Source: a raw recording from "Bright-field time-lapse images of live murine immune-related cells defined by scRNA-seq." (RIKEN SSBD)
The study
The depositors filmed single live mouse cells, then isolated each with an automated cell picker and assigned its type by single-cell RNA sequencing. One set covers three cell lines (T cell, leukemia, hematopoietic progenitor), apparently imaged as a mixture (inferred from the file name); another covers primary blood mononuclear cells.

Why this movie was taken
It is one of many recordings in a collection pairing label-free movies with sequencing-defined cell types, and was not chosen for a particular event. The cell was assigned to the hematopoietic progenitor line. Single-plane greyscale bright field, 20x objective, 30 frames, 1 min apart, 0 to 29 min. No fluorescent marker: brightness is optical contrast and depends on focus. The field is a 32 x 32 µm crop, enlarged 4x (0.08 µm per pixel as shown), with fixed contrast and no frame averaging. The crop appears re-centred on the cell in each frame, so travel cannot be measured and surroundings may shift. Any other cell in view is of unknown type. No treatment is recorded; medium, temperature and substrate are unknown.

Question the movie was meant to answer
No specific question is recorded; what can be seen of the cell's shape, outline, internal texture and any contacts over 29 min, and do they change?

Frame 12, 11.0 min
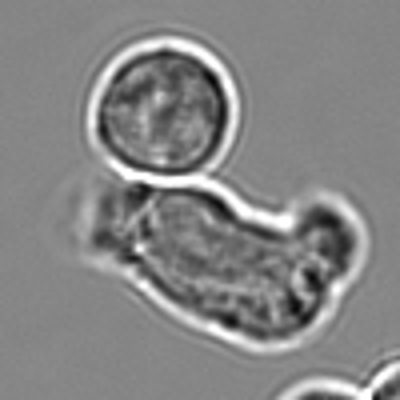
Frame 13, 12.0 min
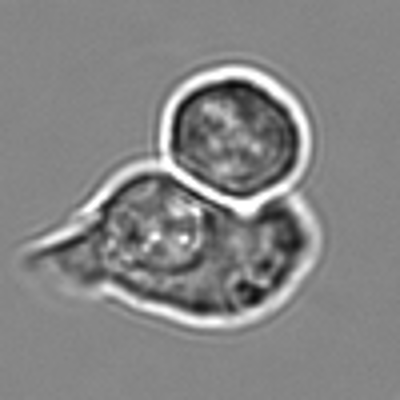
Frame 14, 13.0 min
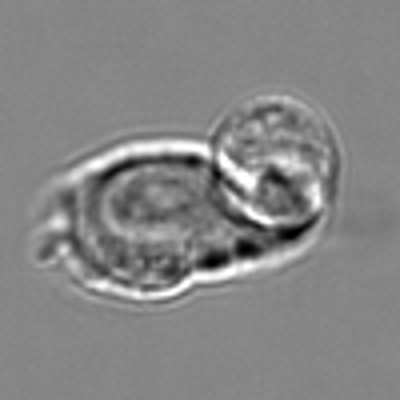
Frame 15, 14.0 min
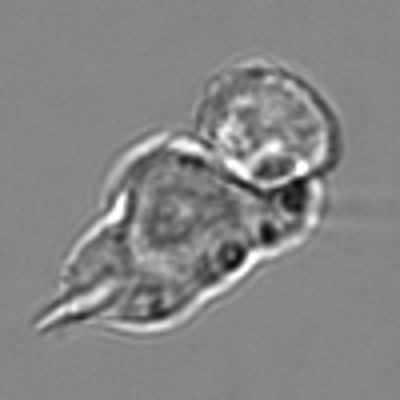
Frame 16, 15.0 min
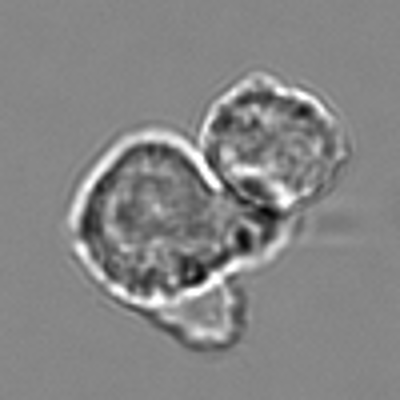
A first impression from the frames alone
The attached round cell passes from the crawler's front half to its tail and stays there as terminal cargo. In the frames, the contact lies near the crawler's ribbed front at 11 min, in the hollow ahead of the rear lobe at 12 min, over the rear at 13-14 min, and at the tail tip by 18-19 min, where it remains. Later fronts mostly form on the opposite side. In leukocytes, bound ligands and beads are known to be swept rearward and capped at the uropod. My inference is that a whole neighbouring cell may be capped in the same way, after which the loaded tail helps set the polarity axis. The simpler alternative is that the crawler slid past a stationary cell and caught it with its last, stickiest part. The notes treat the passing and the tether separately and do not consider capping.

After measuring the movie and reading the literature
Crawling cell slides past another, then tows it
In one movie, a crawling mouse blood-line cell met a smaller cell with its front, slid past it within a minute while the smaller cell stayed nearly still, and then carried it along, mostly on its rear half, until filming ended.

Tests that would decide the mechanism cannot be run here: there is no adhesion, receptor or flow marker, no inhibitor and no stage record, and none of five other movies (all frames viewed) contains a two-cell contact. What follows rests on one pair of cells.

The first reader's geometry is largely right. At 11 min a crawler with a ruffled left front touches a round cell on its front flank; one minute later the contact lies on its rear half. The contact is at 0.26 of the crawler's length at 11 min and 0.67 at 12 min, and its central value is in the rear half in 15 of 15 later measured frames. It is not always at the tail tip: values fall to 0.62 at 15 min and 0.64 at 27 min, and at 20-22 min the answer depends on which protrusion is taken as the front. Several fronts form to the side of the load rather than opposite it.

Capping is not needed to explain the transfer. Although the record says travel cannot be read, a faint background pattern can be aligned between frames. Between 11 and 12 min the round cell moved 1.1 um and the crawler 8.5 um. This alignment could have been fooled by the round cell itself, so I removed that cell with a wide surround, widened the masks and used each half of the image separately; the shift stayed the same. In the next minute both cells moved together, 10.4 and 12.0 um, and by 19 min the round cell had been carried about 32 um. The crawler therefore went past a nearly still cell and then took it along.

Points against: adhesion at first touch is not excluded, since a patch coupled to rearward flow also stays still over the dish. The round cell outpaced the crawler in 5 of 13 later steps. Alignment is less consistent here (18 of 28 three-frame checks) than in the single-cell movies (25-28 of 28). The crop is re-centred on the joined pair, which shifts apparent positions but cannot create the transfer seen within single frames; no averaging or projection was used.

Identity is uncertain. The cell filmed from 0 to 10 min is nearer in place and size to the round cell than to the crawler, so the crawler is probably a newcomer and the progenitor label may not be its own.

No paper accompanies the record. The nearest opened paper, PMC2965768, already shows T-cell uropods keeping contact with other T cells for over 20 min while moving. What is left as new is small: one label-free example of the slide-past that precedes rear-held towing.

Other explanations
1. Capping: bound cell swept rearward by the crawler's cortical flow (about 15%). For: direction of transfer; a flow-coupled patch can also be still over the dish; not excluded. Against: the large change is accounted for by the crawler's advance past a nearly still cell; the later drift is not monotonic (0.67, 0.67, 0.78, 0.62, 0.93, 0.75, 0.83 from 12 to 18 min) and is within front-marking uncertainty.
2. Active crawling or rolling of the round cell to the tail (about 7%). For: if it is the 0-10 min cell, it had moved 2.7-9.2 um/min, and it outpaced the crawler in 5 of 13 later steps. Against: round, and 1.1 um in the key minute.
3. Crop, registration or identity artefact (about 3%). For: the crop is centred on the joined mask; closure is poorer here than in single-cell movies. Against: the key shift survives every masking test and the transfer is visible in single frames without registration.
4. The load sets the polarity axis: untested. The crawler already had a left-facing front at 11 min and formed side fronts while loaded.

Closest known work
PMC2965768 (opened, passages): live imaging of polarised human T cells; the uropod kept contact with target T cells for over 20 min as the cells moved through the field, and contacts were preferentially by uropod; the text cites earlier work that uninfected T-cell uropods mediate contact with other cells. Same: lasting rear-held contact of a moving leukocyte with another whole cell. Differs: HIV-1 Gag-expressing T cells, fluorescent markers; the passages read do not describe a first contact at the front flank followed by sliding to the rear.
PMC5299216 (abstract only): a bead on a fibroblast lamellipodium is carried rearward by actin polymerisation; same idea as capping, different cell and cargo.
PMC2671458 (abstract only) and PMC3757496 (abstract only): PSGL-1, flotillins and related proteins gather or co-cap in the uropod; molecules, not whole cells.

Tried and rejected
The first contact-position script left a halo ring round the cell and misplaced the contact at 11-12 min; redone, except for 20-22 min. The co-motion correlation (cosine 0.74, permutation p 0.0002) is not used: both tracks share the same crop offset. The near-zero shifts in the still control movie are weak support alone, since the crop follows the cell; masking and closure tests were added. Registration could not be chained across frames 20-24, so no continuous path is given there. Searches for towing, rear-held conjugates and progenitor uropods gave no closer match.

